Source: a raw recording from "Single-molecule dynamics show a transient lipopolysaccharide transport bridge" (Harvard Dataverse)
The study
The authors film single dye-labelled subunits of the LPS transport machine (LptA, B, C, D or E), which carries LPS from the inner to the outer membrane, in bacteria inferred to be live Escherichia coli, and follow their motion and spot lifetimes under several conditions.

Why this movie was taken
It is one of many recordings in an arabinose series (labels 0, 1, 5, 15, 30; concentrations unknown). These cells carry arabinose-inducible LptC(G153R), a mutant with disrupted binding to LptA, induced at label 1. Yellow to white is labelled LptC, the inner-membrane-anchored subunit (tag and dye unknown), seen by TIRF, which lights only the cell side next to the coverslip. Blue is cell bodies from one inverted phase-contrast still taken about 22 s earlier, repeated in every frame and possibly offset. Single view, 30.7 µm square, 0.080 µm per pixel; 150 frames 0.10 s apart (0 to 15.2 s), the start of a 51 s recording. No stimulus during the movie. Lightly smoothed, static background subtracted, fixed contrast; no bleach or drift correction. Spots may vanish by bleaching, blinking or leaving the lit zone; some may be dye on the glass. Brightness and spot counts cannot be compared between movies.

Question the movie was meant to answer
How do individual LptC spots move or stay in place over seconds in cells induced to make LptC(G153R) at this dose?

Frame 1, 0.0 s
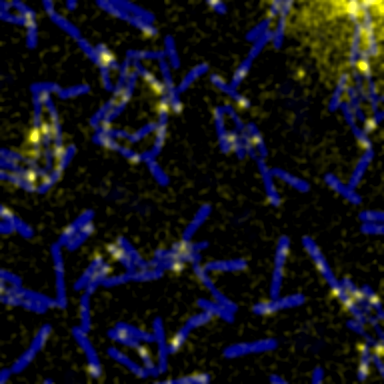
These rod-shaped bacteria, inferred to be E. coli, must move LPS from the inner membrane, where it is finished, to the outer membrane. In work on the Lpt machine, the ATPase LptB with LptF and LptG extracts LPS from the inner membrane and passes it to LptC, whose single membrane helix anchors a periplasmic domain. LptC hands LPS to LptA, which forms a bridge to LptD and LptE in the outer membrane. Outer-membrane proteins generally diffuse very little, so an LptC molecule joined to a complete bridge should be held nearly still, while an unbridged one should wander in the inner membrane. The G153R change weakens LptC's grip on LptA, so the movie probes how much LptC stays tethered. The background does not say whether the dye marks the mutant or another LptC copy.

At the start, labelled LptC is sparse: many rods carry one or a few spots, along their sides or near their ends, while others show none. Fainter, spread-out signal along some cells could be moving molecules blurred within an exposure, or out-of-focus label. The intense haze at one corner and an isolated spot between cells are probably not membrane-anchored LptC. One frame cannot separate tethered from mobile molecules.

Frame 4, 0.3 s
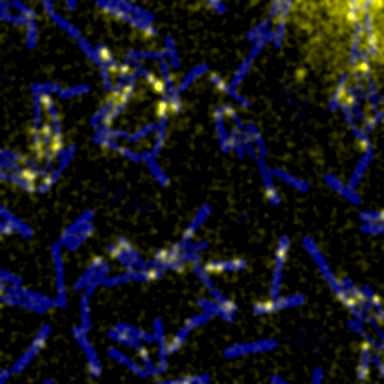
LptC now shows two behaviours side by side, as expected if some molecules wander in the inner membrane while others are held. Along several rods the signal rearranges between exposures 0.1 s apart. The brightest spot in the crowded group near the left edge holds for two exposures, then stretches along the cells and is gone by 0.3 s. A rod near the centre that looked empty gains LptC first at one end, then as a streak and spots along its length. In other work, single-helix inner-membrane proteins move a few tenths of a micrometre in 0.1 s, so unbridged LptC could produce such smears, and molecules could slide round from the unlit side. Blinking, or different molecules appearing in turn, could mimic some of this.

Elsewhere LptC keeps its place: on neighbouring rods in the ring-like cluster, and most firmly at the flank of a rod just below the corner haze, where a bright spot stays within about 0.1 µm in all four exposures. On an upright rod right of centre, LptC becomes compact near one end only at 0.2 s. Any of these may be joined to a bridge, but 0.3 s is too short to distinguish lasting tethering from slow diffusion or a brief pause.

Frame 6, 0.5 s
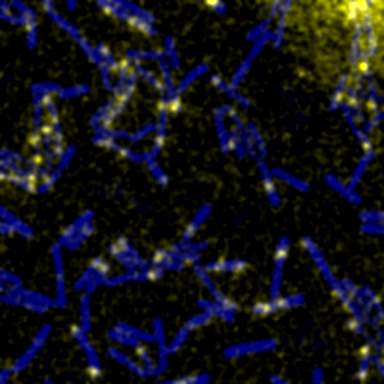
LptC on the upright rod right of centre stays near one end from 0.2 to 0.5 s without measurable movement. A freely wandering single-helix protein would probably have strayed a few tenths of a micrometre by now, so this favours LptC being held there. It may be bridged, though a brief pause or replacement by another molecule at the same site remains possible. Below the corner haze, LptC has been equally still since the first exposure.

Elsewhere LptC keeps redistributing. On the short rod near the centre, the brightest signal shifts inward from one end by 0.4 s, then dims into separate faint patches, consistent with mobile molecules in the inner membrane.

In the ring-like cluster, LptC on one rod stays put through 0.4 s and then fades sharply without an obvious track away. Its neighbour also dims, while an adjacent spot persists. These losses could be bleaching, blinking or release followed by rapid movement, so disappearance alone does not show a bridge breaking. New signal farther along the ring, over 2 µm away, is probably a different molecule: diffusion would rarely carry one that far in 0.1 s.

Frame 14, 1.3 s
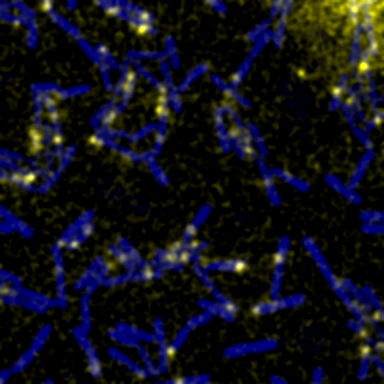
LptC gives a first hold that seems to end in movement. On the upright rod right of centre it stays within about 0.1 µm for ten exposures, from 0.2 to 1.1 s, then lies about 0.4 µm further along the same cell at 1.2 s. If this is one molecule, it was held for nearly a second and then let go; replacement by a second molecule is the alternative. On the short rod just to its left, LptC does not persist: the rod end is empty around 0.9-1.0 s and bright again at 1.2 s, so molecules visit that pole. On the sloping rod below these, LptC keeps to one place from 0.8 to 1.3 s, a brief candidate for tethering.

In the ring, LptC fades at the tip of one rod as bright signal builds on its neighbour, then holds there until 0.9 s. These must be different molecules if the outlines are accurate, because membrane proteins cannot cross between separate cells. The isolated spot outside the cells varies in brightness but never goes dark or moves, which is how a single stuck label looks here, while LptC below the corner haze is just as fixed.

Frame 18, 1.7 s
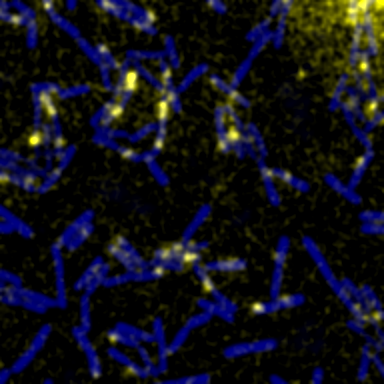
LptC keeps moving on most rods. On the short rod left of the upright one, LptC is concentrated at the far end at 1.3 s, brightens as two spots by 1.6 s, and ends as a dim, nearly even band. This is probably mobile LptC sampling the inner membrane. LptC on the upright rod dims abruptly at 1.4 s, two exposures after it shifted along the cell, with only faint signal nearby later; release followed by fast diffusion would look like this, although bleaching or blinking could also explain the loss.

In contrast, LptC at the end of the rod just below holds its position throughout these 0.4 s. In the left-hand group, an elongated patch tightens into one compact spot, perhaps a molecule slowing or one of two disappearing. It sits beside the cell outline, so image offset or dye on the glass remains possible. Either site could hold bridged LptC, but immobility alone does not show binding to LptA.

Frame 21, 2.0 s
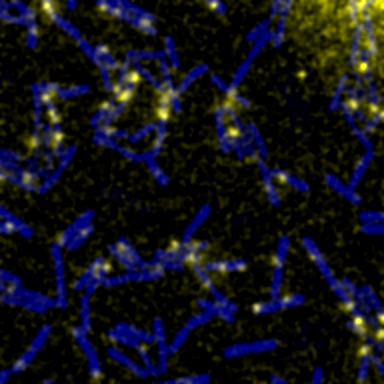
LptC keeps mixing mobile and held molecules, and a few exposures 0.1 s apart show both within one small group. In the loop of rods right of the ring, one LptC spot stays within about 0.2-0.3 µm of its site throughout. A second appears nearby at 1.8 s, lasts two exposures, then gives way to diffuse signal farther along, perhaps a molecule that slipped back into fast diffusion. On the ring's left side, the two bright spots behave differently. The upper one dims at 1.9 s but is compact again by 2.0 s within about 0.3 µm of its old place, so it may have been loosely held. The lower one smears out and LptC next appears elsewhere on the rods, as freely diffusing molecules would do.

LptC at the end of the rod below the upright one has now held since about 1.0 s, which strengthens it as a tethering candidate, and LptC below the corner haze has not moved in 2 s. The compact left-hand spot keeps its place through 1.9 s, then fades without a track, so bleaching, blinking and release all remain open. Faint signal returns near the old site on the upright rod, which could be blinking or a new arrival.

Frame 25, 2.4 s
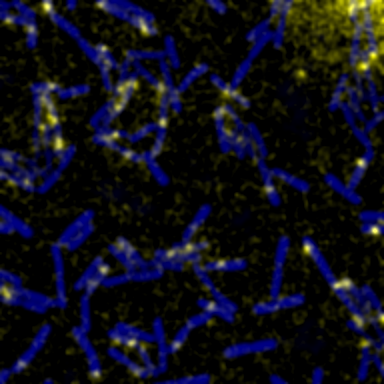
LptC loses one of its clearer holds. At the end of the rod below the upright one, LptC stays within about 0.3 µm to 2.1 s, then dwindles over the next exposures, so the hold lasted about 1.1 s. No track leads away, so bleaching or blinking fits as well as release from a bridge. The spot that held its place in the loop right of the ring also disperses after 2.0 s, which weakens it as a bridged molecule. Steadier LptC remains: below the corner haze it has stayed within about 0.1 µm for 2.4 s, and at the junction of rods just beyond the ring's upper left it has been as still since 0.5 s.

In the left-hand group, two LptC spots about 0.7 µm apart along one rod share it for two exposures, then one compact spot remains near the lower site. One dye may have gone dark, or both molecules may have shifted. On the ring's right side, LptC creeps roughly 0.6 µm along the rod over 0.4 s, more like slow diffusion than firm tethering.

Farther right, LptC on a rod near the edge stays within about 0.2 µm from 2.1 to 2.4 s, a new but brief candidate for tethering.

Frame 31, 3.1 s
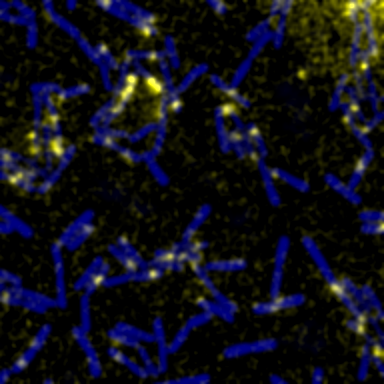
LptC's firmest holds are at sites that have not moved for seconds. At the junction of rods just beyond the ring's upper left, one spot has kept its place since 0.5 s as tightly as the isolated spot outside the cells, about 0.06 µm of scatter, and below the corner haze LptC has done so since the start. Both fit bridged LptC better than slow diffusion, though dye stuck to the glass would look the same. At the end of the broad cell near the top edge, LptC stays from 2.3 to 3.1 s but wanders up to about 0.3 µm, more like mobile LptC confined by the pole. The candidate on the rod near the right edge holds until 2.8 s before it dims.

On the ring's upper right, LptC builds from two adjacent spots into one bright patch by 2.8 s and stays there, probably more than one molecule close together, so its persistence says little about any single one. Opposite, LptC smears along the rod at 2.8 s, condenses at 2.9 s and spreads into separate spots by 3.1 s, as mobile molecules would. In the left-hand group, LptC lingers at the lower site, but repeatedly as two spots, so replacement there is likely.

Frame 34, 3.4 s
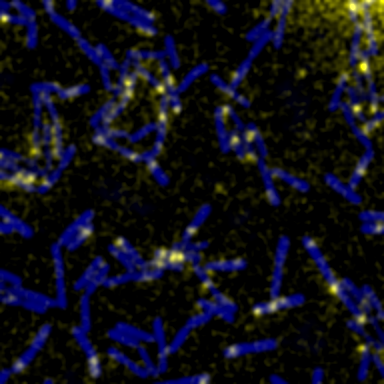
LptC at the junction just beyond the ring's upper left ends its long stay. It holds to 3.2 s, about 2.7 s in all, then lies about 0.35 µm away at 3.3 s and is dim by 3.4 s. If one molecule is involved, the hold ended in movement rather than darkness, as release from a bridge would look. At the end of the broad cell, LptC dims sharply after 3.1 s and leaves only faint signal; bleaching, blinking or release could each have ended that looser stay.

On the ring's upper right, LptC goes from two adjacent spots to one by 3.2 s, then to faint, spread signal. Such separate losses support several molecules in that patch. In the left-hand group, LptC on the right-hand rod stretches into a dim streak by 3.4 s, as mobile molecules would.

Other molecules keep still. Below the corner haze, LptC stays within about 0.1 µm, now for 3.4 s, and a spot in the loop right of the ring also holds. Either could be bridged LptC, but the isolated spot outside the cells stays just as fixed, and at 3.3 s a dim, equally still spot lands between cells, so stillness alone cannot rule out dye on the glass.

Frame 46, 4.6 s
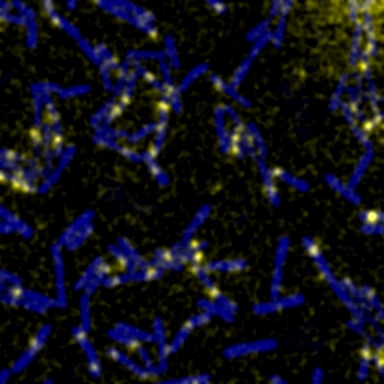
LptC's longest hold is unbroken: at the flank of the rod just below the corner haze it has stayed within about 0.1 µm in every exposure from 0.0 to 4.6 s. That is impossible to reconcile with free wandering, so this may be bridged LptC, although dye stuck to the glass would look the same. If this is the mutant on a bridge, weakened LptA binding has not abolished all long stays.

Two rod ends add candidates. Where two rods meet right of the loop, LptC appears by 3.6 s, settles by 3.8 s and is still there at 4.6 s, flickering in brightness. LptC near the upper end of the long diagonal rod persists from 3.8 s, though it wanders a few tenths of a micrometre and polar confinement could contribute.

On a short rod near the right edge, spread LptC becomes compact at 3.6–3.8 s, then elongates and fades, suggesting brief capture and release. The loop's spots rearrange, weakening the earlier tethering candidate there.

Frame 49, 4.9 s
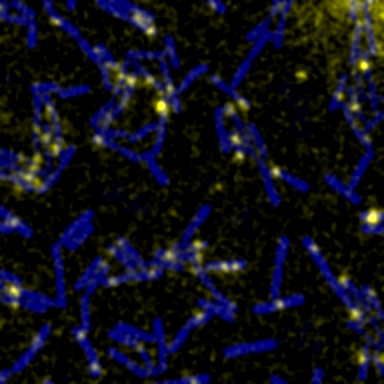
LptC's longest hold continues: at the flank of the rod just below the corner haze it stays within about 0.1 µm, extending that unbroken stay to 4.9 s. Where two rods meet right of the loop, LptC also stays put, now for about 1.1 s since settling, so both remain candidates for bridged LptC. On a short rod near the right edge, a very bright spot is also fixed over these exposures, but several molecules or stuck dye could explain it.

Mobile LptC dominates elsewhere. On the ring's lower left rod, signal spread along the cell at 4.7 s is compact at its outer end by 4.8 s and remains there, perhaps a molecule slowing or confined by the pole. On the ring's right, a spot dims at 4.8 s and recovers by 4.9 s with a few tenths of a micrometre of wander, suggesting blinking and loose confinement. LptC near the long diagonal rod's upper end fades, weakening that candidate.

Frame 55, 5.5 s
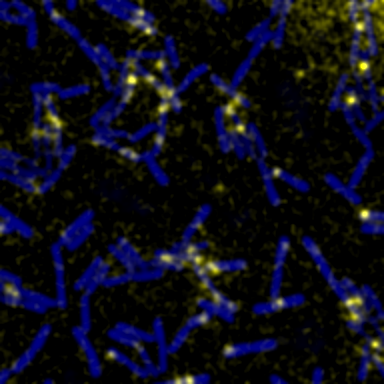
LptC's two steadiest sites both outlast this interval. At the flank of the rod just below the corner haze it stays within about 0.1 µm, now for 5.5 s, and where two rods meet right of the loop for about 1.7 s. Bridged LptC would behave this way, but the isolated spot outside the cells is just as fixed, so stuck dye remains possible.

The very bright LptC spot on the short rod near the right edge holds until 5.3 s, then splits and dims over two exposures, leaving a weaker spot about 0.6 µm away at the cell end. That supports several molecules, at least one of which began moving, and weakens the stuck-dye reading.

On the ring's right, LptC stays compact to 5.1 s, elongates along the rod, then reappears as separate patches, consistent with a pause before renewed diffusion. In the loop, LptC keeps to its lower site through 5.3 s, smears at 5.4 s and is gone by 5.5 s; release, bleaching or blinking all fit.

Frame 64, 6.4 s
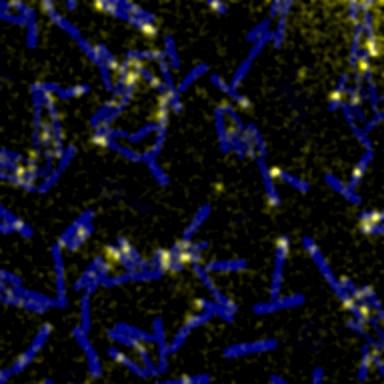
LptC's two long-lived sites outlast this interval too, while most other LptC keeps exchanging places. At the flank of the rod just below the corner haze it stays within about 0.1 µm, now for 6.4 s. Where two rods meet right of the loop the stay reaches about 2.6 s, but LptC dims at 5.9 and 6.3 s and brightens between, so blinking or successive molecules could contribute. Bridged LptC remains possible at both; stuck dye would look the same.

A third site, on a rod farther below the haze, holds within about 0.1 µm until 6.3 s, then shifts about 0.4 µm as it dims, while separate LptC settles nearby from 6.1 s. On the long diagonal rod, LptC pauses from 5.7 to 5.9 s, is smeared at 6.0 s and compact again about 0.6 µm along by 6.1 s, then signal appears nearer the upper end. With no other bright LptC beside it, this is among the clearer cases of brief capture followed by diffusion.

At the ring's lower-left tip, LptC is bright at 5.7 s, lost by 6.1 s and back by 6.3 s. A molecule returning to the pole, blinking or a new arrival could explain that, so recurrence there is not one unbroken tether.

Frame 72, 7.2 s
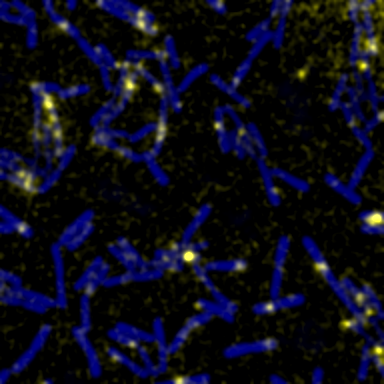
LptC's two long-lived sites now part ways. At the flank of the rod just below the corner haze it still stays within about 0.1 µm, extending that stay to 7.2 s. Where two rods meet right of the loop, LptC dims at 6.7 s, recovers by 6.8 s and is gone by 7.1 s, lost between two exposures after a stay of about 3 s. No track leads away, so a bridge coming apart, bleaching and blinking all remain possible.

In the left-hand group, LptC holds beside the left rod from 6.7 to 6.9 s and then fades. On its neighbour, several spots line up over 2-3 µm by 7.1 s, too far for one diffusing molecule in a single exposure, so several LptC molecules probably share that membrane. At the ring's lower-left tip, LptC stays bright until 6.8 s, then dims and lingers a few tenths of a micrometre farther out until 7.1 s, like temporary polar confinement.

In the central cluster, several spots give way to one bright, compact spot by 7.2 s, perhaps overlapping molecules or one that slowed and blurred less.

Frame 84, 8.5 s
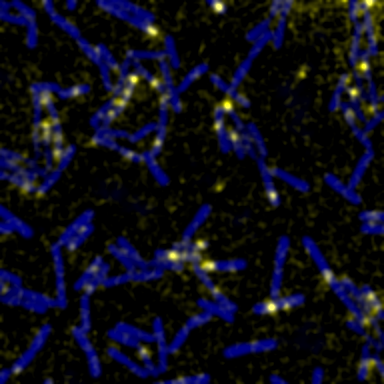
LptC's steadiest site remains unmoved: at the flank of the rod just below the corner haze it stays within about 0.1 µm, now for 8.5 s. That fits bridged LptC, but a dim spot that landed between cells at 3.3 s has stayed fixed for over 5 s too, so dye on the glass can mimic a hold.

On the short rod at the foot of the upright rod, LptC recurs within a few tenths of a micrometre throughout, with fluctuating brightness, suggesting confinement or successive molecules.

Mobile LptC still dominates. On the ring's upper-left rod, a compact spot stretches at 7.4 s, is compact again at the same place at 7.7-7.9 s, then gives way to spots spread over about 3 µm, so several molecules share that membrane. The ring's lower-left tip gains bright LptC at 7.3 s and loses it by 8.1 s, another temporary stay. The central cluster's single spot breaks into several by 7.7 s, supporting overlapping molecules there.

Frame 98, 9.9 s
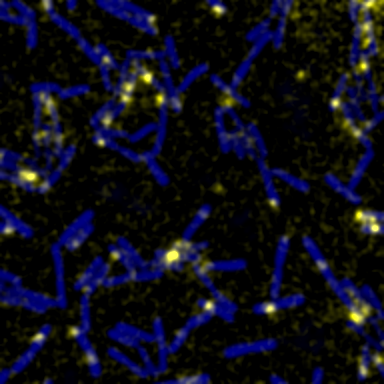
LptC at the flank of the rod just below the corner haze has still not left its site, staying within about 0.1 µm in every exposure and extending the stay to 9.9 s, with only one or two single-exposure dips in brightness. Bridged LptC fits, but the landed spot between cells has also stayed fixed, for over 6 s, so stuck dye remains possible.

New, shorter stays appear in the ring: LptC collects at the lower-left tip from 9.0 s, and on the right side from 9.2 s, each wandering only a few tenths of a micrometre through 9.9 s. Both could be bridged or confined. LptC at the end of the broad cell stays within about 0.2 µm until 9.1 s and then fades; its reappearance where an earlier hold ended suggests that this pole is revisited.

On the short rod at the foot of the upright rod, LptC spreads along the cell by 8.7 s, separates into two spots by 9.2 s and is compact near the old site by 9.9 s, arguing against one continuous tether. In the left-hand group, bright spots form and disperse within about 0.3 s, as brief pauses or blinking would produce.

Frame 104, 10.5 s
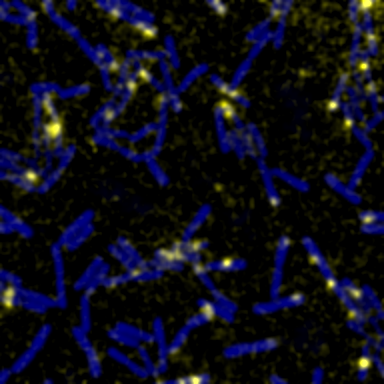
LptC's new holds in the ring part ways. At the lower-left tip, LptC fades after 10.0 s and is gone by 10.2 s, about 1 s after settling, so that was a temporary stay. On the right side it stays put, brightens at 10.1 s, then dims without leaving its site. Release, bleaching and blinking all fit the loss at the tip. On the rod above that tip, LptC creeps about 0.5 µm by 10.3 s, then barely moves to 10.5 s, as if slow diffusion gave way to capture.

On the short rod at the foot of the upright rod, LptC dims as signal appears about 2 µm away at the other end, probably a different molecule. LptC returns to the broad cell's end from 10.2 s, supporting repeated visits to that pole.

Below the corner haze, LptC still has not moved, now for 10.5 s. A spot at the foot of the left-hand group has stayed within about 0.1 µm since 9.7 s, another candidate for tethering.

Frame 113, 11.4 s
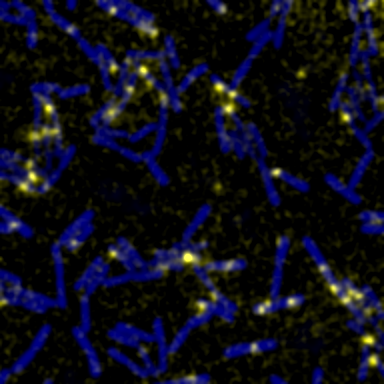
LptC's steadiest site has finally emptied. At the flank of the rod just below the corner haze it keeps its place through 11.3 s at full brightness and is missing at 11.4 s, ending an unbroken stay of at least 11.3 s. Loss within one exposure is what a single dye or a single molecule would do. No track leads away, so a bridge coming apart, bleaching, blinking and loss of stuck dye all remain possible; the landed spot between cells is still in place.

At the foot of the left-hand group, LptC dims to about half at 11.0 s and recovers by 11.4 s but never leaves its site, keeping within about 0.1 µm since 9.7 s. That strengthens it as one held molecule, although neighbours appear beside it and replacement cannot be excluded.

New stays continue. At the top of the ring, LptC wanders only about 0.3 µm over 0.9 s, although other molecules pass close by. On the ring's right side the dim spot brightens again where it sat at 11.2-11.3 s. In the central cluster, one bright spot holds from 11.1 s. On the rod at the foot of the upright rod, LptC ends as two spots about 2.4 µm apart, confirming that at least two molecules share that cell.

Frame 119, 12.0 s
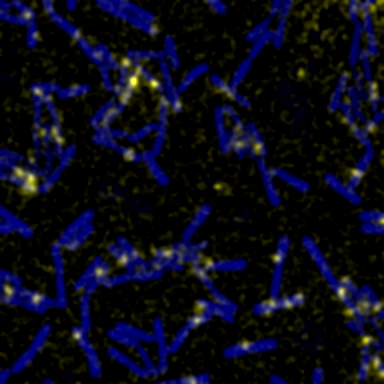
LptC's newest holds now mostly end, continuing the turnover between short stays and diffusion. At the top of the ring, one spot keeps within about 0.3 µm through 11.9 s, bringing that stay to roughly 1.4 s. By 12.0 s the brightest LptC is about 1 µm down the adjoining rod, where weaker signal was already present, so a second molecule brightening is as likely as release and a jump. Below it, streaks along the ring's left side keep changing shape, as mobile molecules would.

The central cluster's bright spot dims at 11.5 s and disperses, so that hold was brief. In the loop, three spots persist to 11.7 s, then disappear one after another, while LptC builds up lower in the group; nothing links them as one track.

Below the long diagonal rod, LptC stays within about 0.2 µm from 11.5 s but dims at the end, a new tethering candidate. At the foot of the left-hand group, LptC keeps its site to 11.9 s, a stay of about 2.2 s, before it blurs together with a neighbouring spot, so its end cannot be assigned to one molecule.

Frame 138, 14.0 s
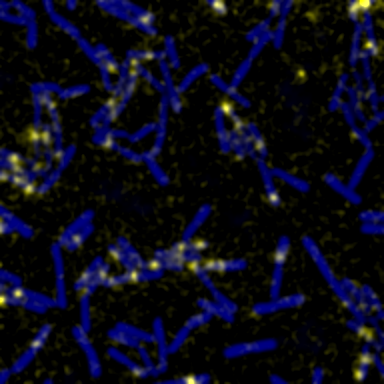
LptC settles into a fresh set of stays of about a second, at different sites from those just lost. On the ring's right side one spot stays within about 0.2 µm from 12.3 to 13.4 s, then dims; this is where LptC also sat earlier, so the site is revisited. At the ring's top another keeps its place from 12.5 to 13.5 s as tightly as the isolated spot outside the cells, and is missing by 13.7 s. LptC on the rod just left of the ring wanders only about 0.3 µm from 12.6 to 14.0 s, and the loop's upper tip holds bright LptC from 13.1 s. These may be brief bridges, polar confinement or successive molecules at one site.

The landed spot between cells holds to 13.7 s and is gone in the next exposure, after about 10.4 s. If that was dye on glass, loss of dye alone could have ended the 11.3 s hold below the corner haze, which vanished just as abruptly.

In the left-hand group, two compact spots at 13.1 s blur and redistribute within 0.3 s, so LptC there remains crowded and largely mobile.

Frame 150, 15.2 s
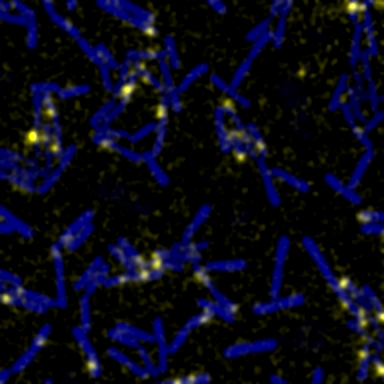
LptC ends the sequence as it began, with stays of about a second or less interrupting movement. On the ring's upper-left rod, LptC gathers at 14.4 s, but it shifts and stretches over about 0.7 µm along the rod and shows two peaks around 14.8 s, before the brightest signal lies farther down the rod at 15.2 s. At least two mobile molecules sharing the membrane fit this better than one held molecule let go. At the top of the left-hand group, LptC stays within about 0.5 µm from 14.2 to 15.0 s, then dims as signal appears over 1 µm away; crowding there prevents linking the two.

At the loop's upper tip, a stay of about 1.5 s gives way by 14.8 s to signal spread into the group. At the broad cell's end, LptC recurs but wanders, favouring polar confinement over tethering. Many spots at the foot of the left-hand group fade, ambiguous with bleaching.

Overall, long immobility is rare but not absent. Without wild-type LptC for comparison, these stays cannot be assigned to LptA bridges.

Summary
In known Lpt biology, LptB with LptF and LptG extracts LPS, LptC receives it at the inner membrane, and LptA bridges it to LptD/E. Outer-membrane proteins barely move, and an inner-membrane protein coupled to them becomes as restricted (shown for TolA, PMC5852019), so bridged LptC should stay nearly still while unbridged LptC diffuses. The G153R change weakens LptC's grip on LptA.

Labelled LptC showed both behaviours throughout. From 0 to 2 s it smeared, split and reappeared along many rods between exposures, as mobile inner-membrane protein would. About 30 stays on cells lasted a second or more with scatter of 0.13 µm or less; with the exposures in random order, and the two longest sites left out, only 3–6 such stays arise, against 29 in true order. The isolated spot outside the cells, present throughout, scatters by 0.06 µm.

The steadiest site, at a rod's flank just below the corner haze, was occupied in every exposure from 0.0 to 11.3 s and empty at 11.4 s. Other long stays were where two rods meet right of the loop (about 3.8–7.0 s), at the junction beyond the ring's upper left (0.5–3.2 s, then a dimmer spot nearby at 4.1–9.7 s), and at the foot of the left-hand group (9.7–11.9 s). Most stays went dark without a track, leaving release, bleaching and blinking unresolved. Signal on cells fell by about 30% over the movie.

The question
Partly answered. At this dose, LptC mostly wanders or pauses for about a second or less; only about 6% of the spots seen on cells belong to tight stays of a second or more. Redistribution is clear at 1.3–2.0 s and 7.2–8.5 s. The longest hold is seen at 0.0, 2.0, 4.9 and 9.9 s and is lost by 11.4 s. Holds apparently ending in movement appear on the upright rod at 1.1–1.2 s and on the long diagonal rod at 5.9–6.1 s.

The movie cannot give binding lifetimes, because crowded molecules exchange, dyes darken and stuck dye looks tethered: a spot that landed between cells at 3.3 s held for 10.4 s and vanished as abruptly as the longest hold. Nor can it show whether G153R shortens stays. In two uninduced movies, tight stays make up 10–12% of spots, inside the 6–16% spread of three movies at this dose, and those movies are less crowded. There is no wild-type comparison, and the dye may not mark the mutant.

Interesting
1. LptC returns to particular places. The ring's right side is held from 9.2 to 11.4 s, empties for over half a second and is held again from 12.2 to 13.6 s within about 0.3 µm; the broad cell's end is held near 2.3–3.1 and 8.2–9.1 s. This could mean polar confinement, clustered bridge sites or blinking molecules. Recurrence is fairly sure, its cause is not. Map many tracks in cell coordinates against simulated diffusion, and co-label LptD.

2. A cell can look empty and still hold LptC. The isolated rod near the lower middle is blank at the start and for most of 8.5–11.1 s, but shows LptC at 7.3–8.4 s and 11.2–13.2 s. Molecules may slide round from the unlit side, blink or be few. Fairly sure of the pattern; a brief view should not be read as a cell lacking LptC. Test with a constitutive membrane marker and whole-cell illumination.

3. Some LptC seems to switch between holding and moving, as at 0.2–1.3 s on the upright rod and 5.7–6.1 s on the long diagonal rod. This could be short-lived capture by LptA or by LptB with LptF and LptG. Low confidence, since molecules may be swapped. Sparser labelling, faster imaging and LptA depletion would test it.

